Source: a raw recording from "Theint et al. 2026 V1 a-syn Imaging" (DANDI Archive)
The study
Lewy body dementias involve alpha-synuclein aggregates in cortical neurons and impaired visual perception. Thy1-jRGECO1a mice were injected in primary visual cortex (V1) with alpha-synuclein pre-formed fibrils, which seed aggregates, or a control solution, then imaged awake through a cranial window over the following months.

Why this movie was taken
It belongs to the drifting-grating sessions, 5 months after injection; the file does not say which injection this mouse got. Awake, head-fixed; two-photon imaging of upper-layer V1. The red calcium indicator jRGECO1a brightens in neurons and their processes when they fire; it does not report aggregates. Left: fluorescence, fixed contrast. Right: same field, dF/F against each pixel's 30th percentile in this clip, black 0%, white +60%; faint flickering grain is photon noise. By protocol, gratings in one of 8 directions were shown to the opposite eye for 1 s, with 3 s gray between; onsets and directions are not in the file. Excerpt of 59.6 s (raw frames 661-1260 of 1500, 10 Hz), 4 averaged per frame (0.4 s), so fast events are blurred. Smoothed; rigidly aligned; motion in depth and bleaching uncorrected. Pixels 1.1 µm; orientation may be rotated or mirrored.

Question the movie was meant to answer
How does cortical alpha-synuclein pathology affect visually evoked neuronal activity in V1? This clip alone cannot compare treatments.

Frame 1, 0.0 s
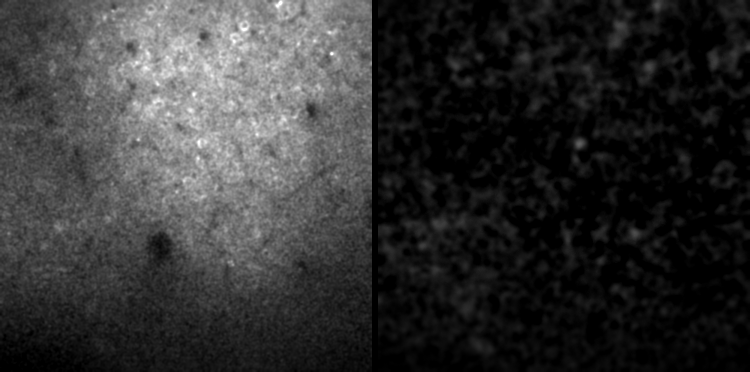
The tissue is upper-layer primary visual cortex in an awake mouse, where Thy1-driven jRGECO1a labels mainly excitatory neurons. Several somata appear as rings because the indicator fills the cytoplasm and is largely kept out of the nucleus. The haze between them is neuropil, the mesh of dendrites and axons, and the dark round or streak-like gaps are probably blood vessels, which lack indicator. Labelled tissue fades toward one edge, so neurons there would be harder to detect.

When a neuron fires, calcium enters through voltage-gated channels and binds the indicator, which brightens quickly and dims over several hundred milliseconds as calcium is cleared. In mouse V1, many excitatory neurons prefer particular grating directions, and firing is usually sparse, also shaped by arousal and running. The experiment asks whether seeded alpha-synuclein pathology alters these responses; aggregates themselves are invisible here, and the treatment is unknown.

At this moment the network is mostly quiet. Nearly all the field sits near its own baseline, with one compact, soma-sized rise of modest amplitude near the centre, coinciding with a bright cell body. That neuron has probably just fired or is still clearing calcium. With no stimulus times, I cannot say whether a grating drove it.

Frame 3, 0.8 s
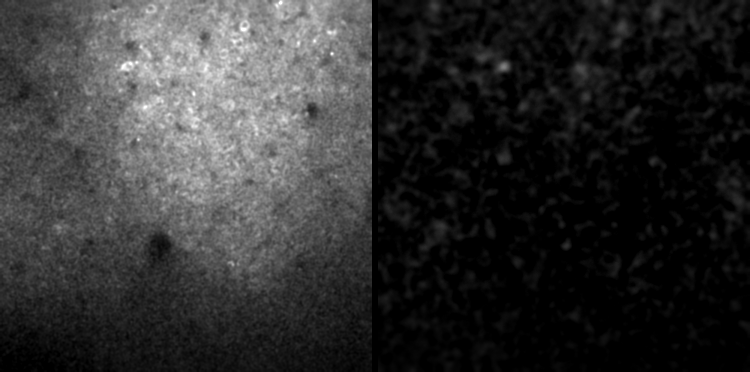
Firing passes from one neuron to another while the network as a whole stays quiet. The central soma goes from about 25% above its surroundings at 0.0 s to 17% at 0.4 s and level with them by 0.8 s. Over the same 0.8 s a compact rise of about 25% appears at a pair of ring-shaped cells nearer the well-labelled edge. Calcium clearance in the first and a new burst in the second would fit: in anesthetized Thy1-jRGECO1a mice the indicator's half-decay in V1 neurons is only 110-180 ms (PMC6181368), so two frames are enough to lose a short burst.

The thin, dark, probable vessels keep their contrast with the surrounding tissue through this change, so the handover is unlikely to be a tilt or shift of the focal plane, although a very small one cannot be excluded. This supports the earlier reading that the central cell had just fired. Most of the neuropil stays near baseline, with no population-wide response of the kind a strong shared drive might produce.

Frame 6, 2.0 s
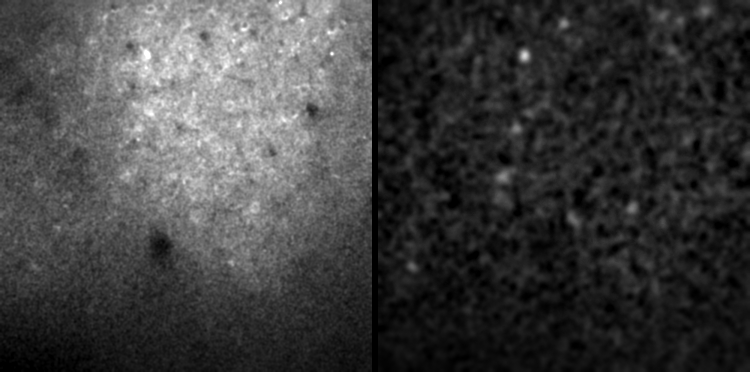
Neuropil over the well-labelled half of the field becomes more active, rising by nearly a tenth in one step at 1.2 s and staying raised at 1.6 s. A small group of neurons fires with it: by 1.6 s three somata near the labelled edge brighten together in one 0.4 s step, to 25-30% above their surroundings. Shared input could recruit a few somata while raising calcium in many dendrites and axons. A grating or a change in arousal would fit equally well.

By 2.0 s the three somata have lost about half or more of their rise, a pace that fits calcium clearance after a short burst. A different neuron farther from them takes over, about 30% above its surroundings. The neuropil does not switch off with the first group; it eases slightly where it was strongest and rises in the poorly labelled tissue, so the shared activity spreads more evenly over the field. The thin, probable vessels keep their contrast throughout, so this change of active cells is more likely firing than refocusing.

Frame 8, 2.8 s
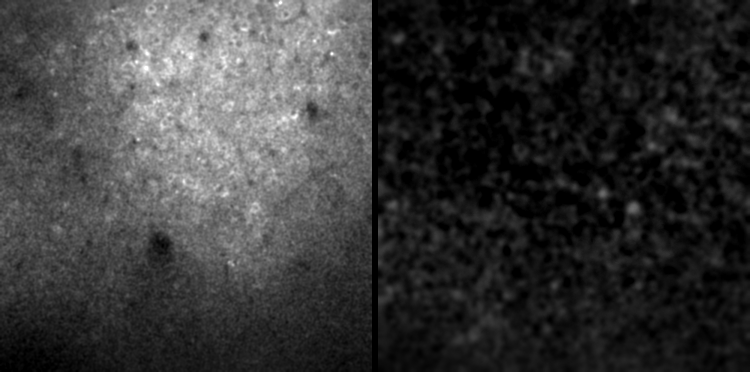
The local network goes quieter, with one neuron as the main exception. A ring-shaped cell toward the poorly labelled side is raised throughout, about 15% above its surroundings at 2.0 s and a little over 20% at 2.4 and 2.8 s. It holds its place while its surroundings change, so it is the best candidate here for sustained firing: a single short burst should clear within a few tenths of a second, so further spikes probably top up its calcium.

The strong cell from 2.0 s weakens stepwise, from about 29% to 22% and then 11%. That fits clearance after firing that lasted somewhat longer than one brief burst. At 2.4 s its signal looks smeared because a neighbouring soma also rises.

Neuropil stays raised at 2.4 s, also in the poorly labelled tissue, and drops toward baseline by 2.8 s. Since the thin, probable vessels keep their contrast, less shared synaptic input explains this better than a depth shift.

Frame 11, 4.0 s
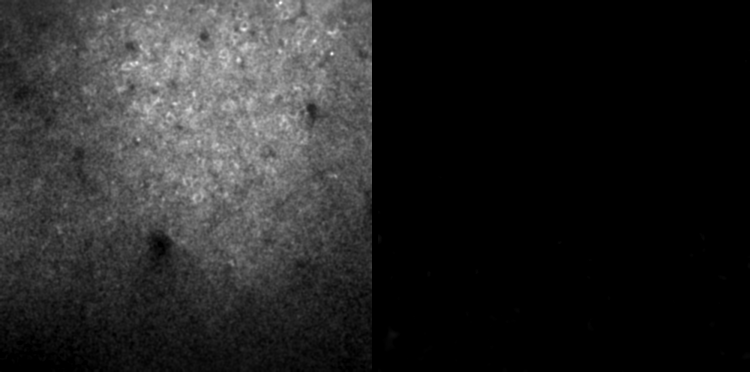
One neuron near the middle of the field fires a short burst. Its ring stands about 22% above its surroundings at both 3.2 and 3.6 s, in the same place, and is level with them again at 4.0 s. Holding for two frames suggests more than a single spike. The ring-shaped cell singled out earlier is nearly back to its surroundings by 3.2 s, as expected once its firing stopped. Neuropil rises again at 3.2 s and eases at 3.6 s, so the shared activity flickers rather than ending smoothly.

At 4.0 s nearly all the tissue drops by about 15% in one step, including the poorly labelled region, while rings and vessels stay sharp. A loss of shared input could do this: with an indicator half-decay of 110-180 ms in anesthetized Thy1-jRGECO1a mice (PMC6181368), most of the neuropil calcium signal can clear within 0.4 s. Neuropil activity in mouse V1 is also known to be coherent over at least 200 µm (PMC5519560). A common change in excitation or detection would look similar, so the blank dF/F shows a low point but not proven network silence.

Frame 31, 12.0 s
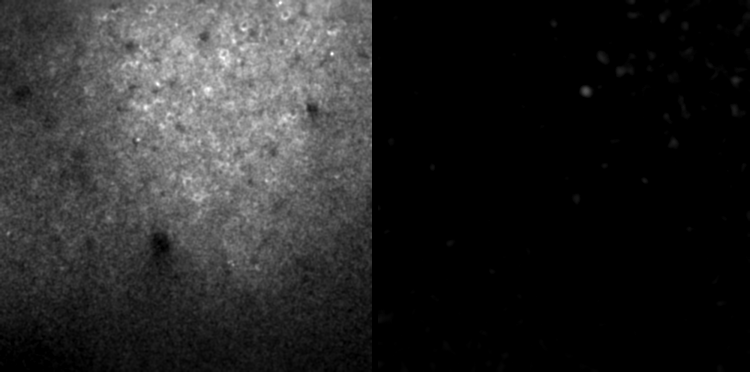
The network goes through two shared bursts of activity separated by a trough. Neuropil jumps about 25% above its low point by 5.2 s, stays raised until 7.6 s, and is low from 8.0 to 8.8 s. It is partly back at 9.2 s, peaks at 10.4 s and is low again by 11.6 s. Rises near 1.2, 5.2 and 9.2 s, and troughs near 4, 8 and 12 s, recur about every 4 s, the spacing of the gratings.

Different neurons join each burst. A soma in the middle of the labelled region is up from 4.8 to 5.6 s, and another nearer the labelled edge peaks at 6.8 s. That second soma is up again at 10.0 and 10.4 s, and a cell toward the side holds 36-37% above its surroundings in both frames. By 12.0 s one soma stands out against quiet tissue and probably fired alone.

The lumen of the large, probable vessel rises with the tissue around it, by about 17% at 10.4 s, so it carries light from labelled tissue above or below. Vessel contrast does not change, which argues against depth shifts; a common gain change is harder to exclude.

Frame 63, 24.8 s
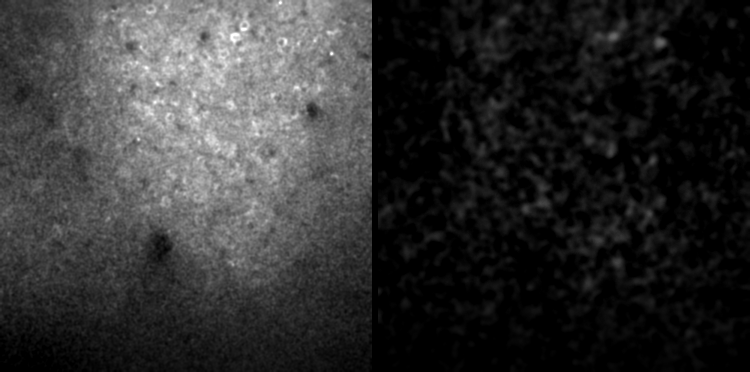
The local network passes through three more shared bursts and begins a fourth rise. Neuropil is raised from 12.8 to 15.6 s, 17.2 to 20.0 s and 21.2 to 23.6 s, with troughs at 12.4, 16.0-16.8, 20.4-20.8 and 24.0-24.4 s. Each rise follows the last by about 4 s, as grating-driven input would produce.

Individual neurons fire within the bursts. One deep in the labelled region climbs to nearly 50% above its surroundings at 13.2 s and clears by 14.8 s. The soma that peaked at 6.8 and 10.0 s peaks again at 14.4 and 18.8 s, late in each burst. At 21.6 s two somata are strong and fade in place by 22.8 s. A third is up at 21.2 s and again at 22.4 s, as after two bursts. The side cell active at 10.0 s reaches about 45% at 22.8 s, its second strong response.

Screen light alone would not explain the shared swing: it would add equally everywhere and lift poorly labelled tissue by the larger fraction, but fractional changes are similar. Stimulus-linked arousal or facial movement could still contribute to the drive.

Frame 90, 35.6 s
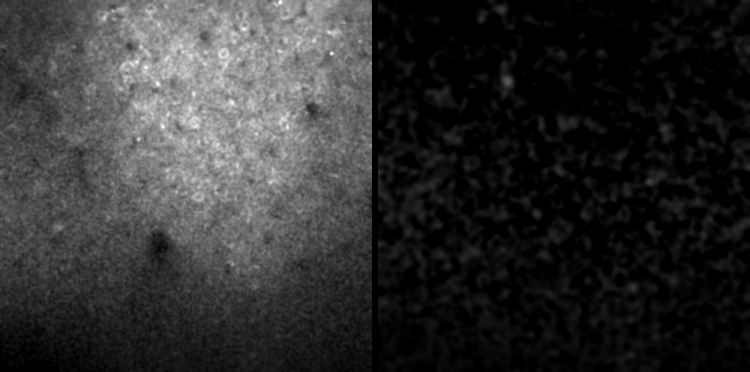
The local network goes through two full active spells, an unusually long trough and a brief third burst. Neuropil is raised from 25.2 to 27.6 s and from 28.8 to 31.6 s, with a trough at 28.0-28.4 s between them. It is low again by 32.4 s, on the 4 s schedule, but stays low until 33.6 s, then climbs sharply between 34.0 and 34.4 s and is already fading by 35.6 s. This rise comes about 1 s late and is short, so one presentation may have driven the network weakly, or arousal may have dipped. The cycle itself continues.

The soma that recurs late in the bursts is strong at 26.4-26.8 s, weak near 30.4 s and up again at 34.4-34.8 s. The mid-field neuron that fired at 3.2 s is up again at 31.2 s and more weakly at 34.4 s, so it too is recruited repeatedly. A neighbouring cell reaches over 40% above its surroundings at 35.2 s and fades in place to about 20% by 35.6 s, as after a short burst. Poorly labelled tissue follows the same course, as expected if neuropil there shares the input.

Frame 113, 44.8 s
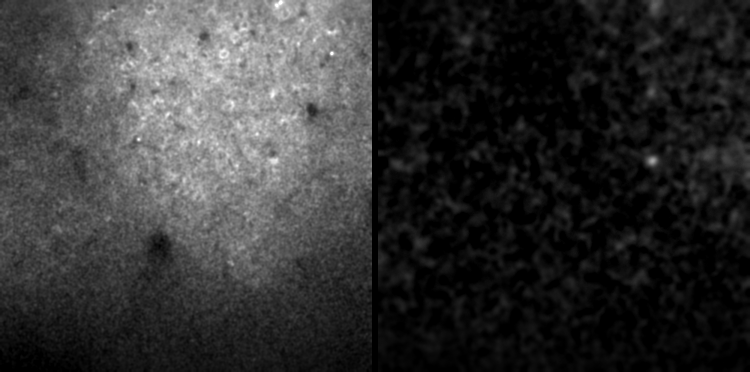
The local network goes through two long active spells, each ending in a trough. After only a shallow dip at 36.0 s, neuropil climbs to a peak at 37.6 s and is still raised at 39.2 s. It falls about 17% in one step at 39.6 s. A second spell runs from 40.8 to 42.8 s, then signal falls more gradually from 43.2 s to a low at 44.4 s. Both spells outlast a 1 s grating. With an indicator that halves in 0.1-0.2 s, this suggests firing that continues into the gray period or responses to grating offset.

Different neurons join in turn. At 38.8 s several somata flare together, including one toward the poorly labelled side at about 34% above its surroundings. One near the well-labelled edge stays up from 40.8 to 41.6 s, and two deeper ones are clearest at 41.6 s and lost by 42.4 s. The side cell active at 10.0 and 22.8 s fires again at 42.4 s, and the late-burst soma peaks at 38.8 and 42.8 s. At 44.8 s neuropil is recovering and one soma beside a small dark gap stands out by about 33%.

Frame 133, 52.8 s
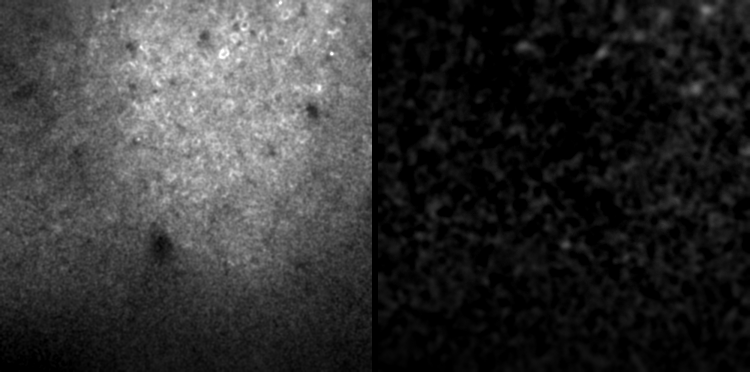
The shared activity runs through another full spell and a choppier one, with a few neurons firing at their own times. Neuropil is raised from 45.2 to 47.6 s, low at 48.0-48.4 s, up again from 48.8 s with a brief dip at 49.6 s, and low at 51.6 s. The 49.6 s dip falls by about a tenth and largely recovers in 0.4 s. An indicator this fast could follow such a change in neuropil firing, though a momentary change in collected light would look alike.

The late-burst soma rises modestly at 46.8 s and to about 27% above its surroundings at 50.8 s. The mid-field neuron seen at 3.2 and 31.2 s is up at 47.6 s. The soma singled out at 44.8 s is up again at 49.2 and 49.6 s. Another near the labelled edge flares at 51.2 s, just as its surroundings go dark, so not every cell follows the neuropil. A ring near that edge is clearest at 52.4 s, at about 29%, and fades by 52.8 s.

At 52.0 s the poorly labelled tissue has already recovered while the well-labelled region lags, so the trough does not lift everywhere at once.

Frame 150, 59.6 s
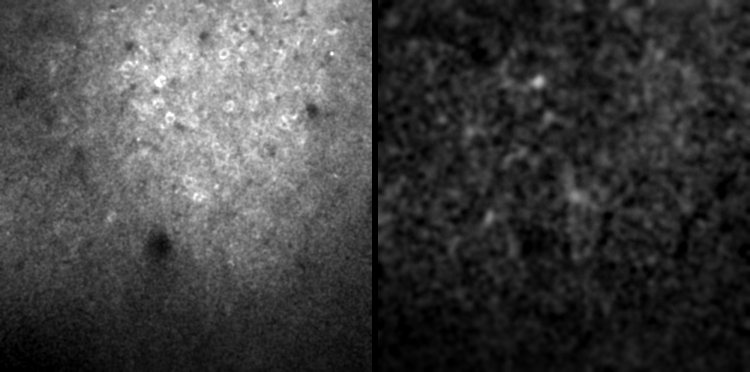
The local network completes another active spell, passes a trough and begins a last burst in which neurons fire in succession. Neuropil is raised from 53.2 to 55.6 s, and the side cell that fired at 10.0, 22.8 and 42.4 s fires a fourth time at 54.4 s. Nearly all tissue is low from 56.0 to 56.8 s, then rises in one step at 57.2 s, in phase with earlier rises.

One soma near the well-labelled edge flares at 57.2 s and fades in place by 57.6 s, as after a short burst. The late-burst soma rises at 58.0 s, peaks at 58.4 s and is gone by 59.2 s, as at 50.8 s. A neuron strong at 21.6 s flares at 58.4 s too, by about 50%. The mid-field soma is faint at 58.4 s, stronger at 59.2 s and still up at 59.6 s, with a thin streak that may be its dendrite; it again follows the others. The brightest cell at 59.6 s is a neighbour of the late-burst soma, not its return.

Repeated order of this kind favours neuronal timing over chance. Without stimulus times, no single cell can be called grating-driven.

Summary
Excitatory neurons in upper-layer V1 carry jRGECO1a in their somata and neuropil. Firing admits calcium, which brightens them, and clearance dims them quickly: the half-decay is 110-180 ms in V1 neurons of anesthetized Thy1-jRGECO1a mice (PMC6181368). Over 59.6 s the network alternates between active spells of about 3 s and troughs of about 1 s, a swing of roughly 20-25%. The cycle is 4.0 s, matching the stimulus protocol. Troughs fall near 4, 8, 12, 16, 20.5, 24, 28, 33, 36 (shallow), 40, 44, 48, 51.6 and 56 s.

Single neurons keep the same rhythm but at their own times. One soma brightens late in most spells (clearly near 6.8, 10.0, 14.4, 18.8, 26.4, 34.8, 38.8, 42.8, 46.8, 50.8 and 58.4 s, weakly near 22.4 and 30.4 s). Another fires strongly in only four of fifteen cycles (10.0, 22.8, 42.4 and 54.4 s). Thin vessels keep their contrast in every phase of the cycle, so refocusing is not a likely cause. Poorly labelled tissue swings by the same fraction as well-labelled tissue, so screen light, which adds equally everywhere, is not the main cause either. A stimulus-locked change in gain remains possible for the shared part, so trough depth does not measure network silence.

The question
The movie does not answer how alpha-synuclein pathology affects visual responses. Treatment is unknown, aggregates are invisible, and this clip offers no treatment comparison. It does support a narrower point: this V1 area, 5 months after injection, retains stimulus-linked activity. About 120 soma-sized spots lock to a 4.0 s period here, against none or one when cycles are shuffled or the period is set to 3.85 or 4.15 s. A second grating session of this mouse shows the same locking, as does a grating session of another mouse; this mouse's black-screen session a month earlier does not, although its neurons are active. Because onsets and directions are missing, direction tuning and response latency cannot be measured. The answer needs those times and matched fibril- and control-injected mice.

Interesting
1. The late-spell soma responds in most cycles, while the side cell responds in four of fifteen. With eight directions, the first would fit a broadly tuned neuron and the second a cell preferring one direction or a pair of directions. I am confident both are calcium, much less so about tuning. Aligning their traces to direction and pupil size would test it.

2. Neurons peak at different phases of the cycle: in the last burst one at 57.2 s with the neuropil rise, the late-spell soma at 58.4 s, and the mid-field soma at 59.2 s. The last two keep late positions in many other cycles, so the order is probably real. They might prefer grating motion, offset or the gray period. Longer gratings at single-frame resolution would separate these.

3. The active spell is about as long as the gray period, and the trough about as long as a grating. Either the response continues well past the grating, or neuropil is lower during it. My confidence is low without onsets. Neuropil in mouse V1 responds reliably to gratings and is coherent over at least 200 µm (PMC5519560), which fits a shared swing across the field. Recording the screen's timing, with a calcium-insensitive second fluorophore to catch gain changes, would decide.

